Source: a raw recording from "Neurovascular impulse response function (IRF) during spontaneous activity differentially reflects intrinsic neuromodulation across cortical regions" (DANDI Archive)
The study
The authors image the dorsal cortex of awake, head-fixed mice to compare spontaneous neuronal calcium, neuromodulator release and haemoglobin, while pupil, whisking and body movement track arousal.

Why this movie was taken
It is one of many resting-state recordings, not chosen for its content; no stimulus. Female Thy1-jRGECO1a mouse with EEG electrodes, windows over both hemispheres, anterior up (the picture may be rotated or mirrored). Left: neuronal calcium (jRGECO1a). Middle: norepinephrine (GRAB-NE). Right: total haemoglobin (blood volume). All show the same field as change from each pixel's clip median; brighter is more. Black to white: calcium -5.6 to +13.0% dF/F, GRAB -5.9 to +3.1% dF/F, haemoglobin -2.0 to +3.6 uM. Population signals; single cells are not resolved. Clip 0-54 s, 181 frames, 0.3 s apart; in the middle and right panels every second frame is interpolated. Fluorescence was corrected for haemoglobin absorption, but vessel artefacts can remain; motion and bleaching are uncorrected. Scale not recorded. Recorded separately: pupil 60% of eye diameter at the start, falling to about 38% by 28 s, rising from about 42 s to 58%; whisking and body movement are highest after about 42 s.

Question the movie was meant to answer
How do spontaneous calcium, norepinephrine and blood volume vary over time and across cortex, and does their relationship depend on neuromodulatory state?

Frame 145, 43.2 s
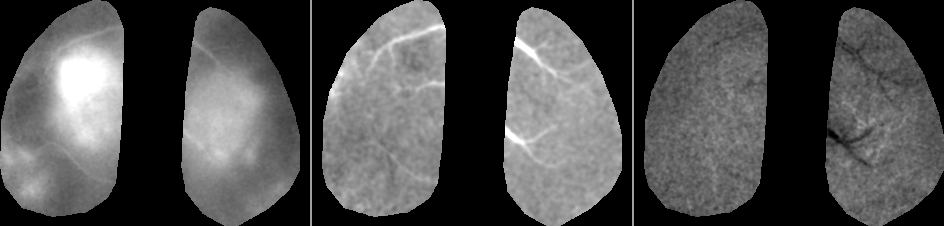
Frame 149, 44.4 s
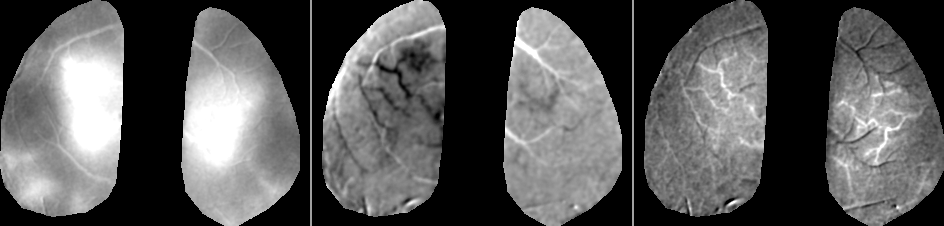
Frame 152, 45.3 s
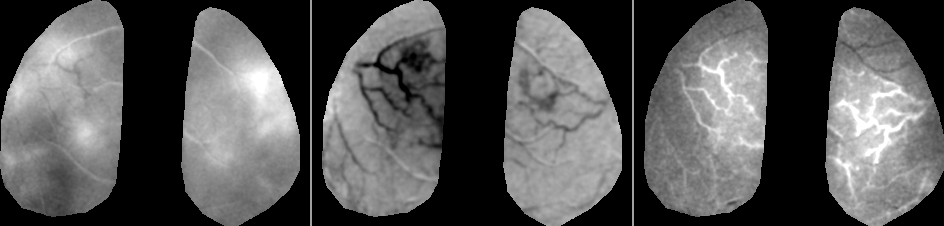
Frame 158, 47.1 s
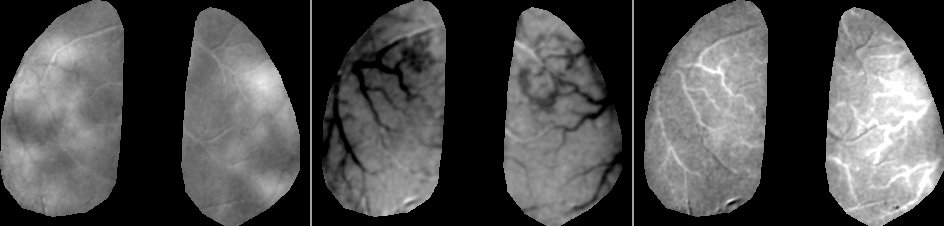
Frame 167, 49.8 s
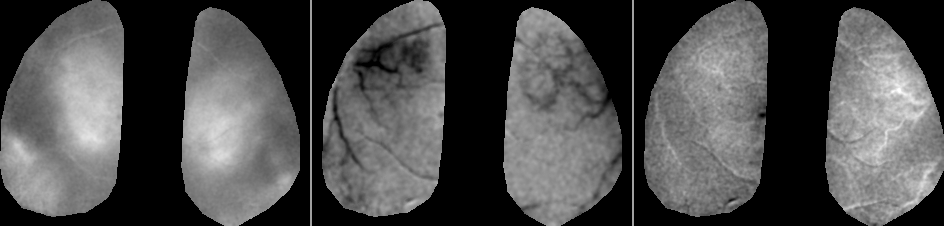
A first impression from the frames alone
Vascular response moves along one connected surface tree from medial branches back to the lateral trunk, as in upstream conducted dilation. Seen: in GRAB-NE, where blood absorption darkens these vessels, medial branches over the burst are dark by 44.4-44.7 s. The lateral trunk thickens and darkens at 45.3-46.2 s, and the lateral rim vessels are darkest at 47.1-47.7 s. By 47.7-49.2 s the distal medial branches have faded while trunk and rim remain dark. The haemoglobin panel shows the same medial-then-lateral order, more faintly. Established: branches of the middle cerebral artery generally enter dorsal cortex from the lateral side, and dilation can be conducted upstream along endothelium. Inference: the order is downstream to upstream, against flow. This hemisphere's lateral cortex fired more weakly at 45.0 s than the other's, so local lateral firing alone explains its strong rim response less well. The notes list conduction only as a side possibility.

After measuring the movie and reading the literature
Artery swelling moves outward, as nerve activity does
As one mouse became aroused, surface arteries filled first near the midline and later towards the side of the brain; nerve activity had shifted the same way, so the order does not show a signal travelling up the artery wall, although a small such signal cannot be excluded.

Several tests that the conduction claim needs cannot be run: raw reflectance, artery identity from oxygenation, a speed, and many events. What follows rests on one event, with three held-out periods in two mice.

As the mouse roused near 42 s, medial calcium surged and surface vessels filled. The medial-then-lateral order is real. In haemoglobin, half-rise runs from 43.5 s in medial branches to 44.8 s at the lateral trunk and about 46.5 s along most of the rim vessel. But the rim vessel has no visible link to the trunk, four of its five segments rise together, and its lasting darkness in GRAB is partly display clipping.

Calcium moved the same way, peaking medially at 43.2-44.4 s, beside the trunk at 45.6 s and beside most of the rim at 46.2 s. In this movie haemoglobin timing follows local calcium timing in both hemispheres (0.79, 0.82). This does not generalise: over three movies it holds in 3 of 6 hemisphere-events, is near zero in two and negative in one.

Other bursts test conduction. A second medial burst raised distal haemoglobin 1.98 µM and the trunk 0.17 µM, where local calcium did not change. That burst was smaller and the trunk already dilated. Adding downstream calcium to local calcium worsened held-out prediction in 8 of 8 trunk segments for this burst, 8 of 8 for the same mouse's other recording and 9 of 10 in another mouse. Simulated conduction equal to the local share was detected in 90% of runs, but a 0.3 share in only 58%, near chance. A large linear share is disfavoured; a small one is untested.

Evidence the other way is not trivial. The left trunk leads its local prediction by about 0.5 s while nearby tissue does not. Downstream calcium improves the fit within the first event, and in the other mouse it alone fits the whole clip better than local calcium in 7-10 of 10 segments. Delay grows along the posterior trees, though tissue shares it.

Could processing have made the order? Interpolation limits timing to 0.6 s, and median subtraction is a constant per pixel, so neither creates a shift over several samples. Motion was uncorrected and could distort single frames. The 54 s excerpt limits the number of events.

Seen: the order and the matching calcium shift. Untested: the cause. Local coupling to moving activity is the likelier reading of this event, about 60%. Stimulus-evoked upstream pial dilation in awake mice is already published (PMC7481125); the source paper was not found.

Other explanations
1. Upstream conducted dilation as the MAIN cause of the order: about 12%. For: published mechanism, left trunk lead, in-sample fits in rec_16137899. Against: second burst, held-out tests, rim rising at once, no link seen.

2. A wider arousal or systemic step, or regional differences in response speed, as the main cause: about 18%; more likely as a contributor to the rim. For: left rim and right posterior lateral end rise at 46.4-46.6 s; tissue shares the delay (right 0.42 against vessel 0.39 s; left 0.27 against 0.72 s). Against: lateral calcium peaked at 46.2 s on the left; no pressure record.

3. Artefact or none of these as the main cause: about 10%. HbT order spans several real samples and is independent of GRAB clipping, but motion was not corrected.

These with the best explanation (60%) make 100%. A minor conducted share in the left trunk alongside local coupling is compatible with the best explanation, about 25%; an artery simply leading bulk tissue is the ordinary alternative (weaker lead also at right: -0.12 against +0.12 s).

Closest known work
Nearest opened: PMC7481125 (passages). Awake mice, stimulus-evoked retrograde pial dilation, HbT about 1.6 mm/s, diameter 1.15 mm/s. Same: upstream direction, pial arteries, HbT delays. Differs: repeated controlled stimulus, versus one spontaneous arousal event with moving calcium. Left as new: only the spontaneous setting, and conduction is not shown here.

PMC8270975 (opened, passages): onset order varies among cortical arbours; pial vessels sometimes as fast as penetrating arterioles; calcium-vessel transfer functions. Differs: single-whisker stimulus, two-photon, small arbours.

Not opened, abstracts only: PMC6286957 (gap junctions, anaesthetised rats) and PMC7935492 (endothelial TRPA1, retrograde signals); PMC11209646 (arousal, wide-field voltage and haemodynamics).

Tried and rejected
- GRAB darkness for timing or persistence: clipped.
- Vessel-minus-flank HbT: noisy at 0.6 s, kept as a check.
- In-sample gain from a downstream term: reported, but not taken as evidence for conduction because it fails held out.
- Posterior-tree residual delay as conduction: delay also in flanking tissue.
- Reader's 'weak lateral firing': calcium beside trunk and rim still rose about 8-12%.
Tests needed but not possible: raw reflectance, motion correction, artery identity from oxygenation, speed (no scale), many events.

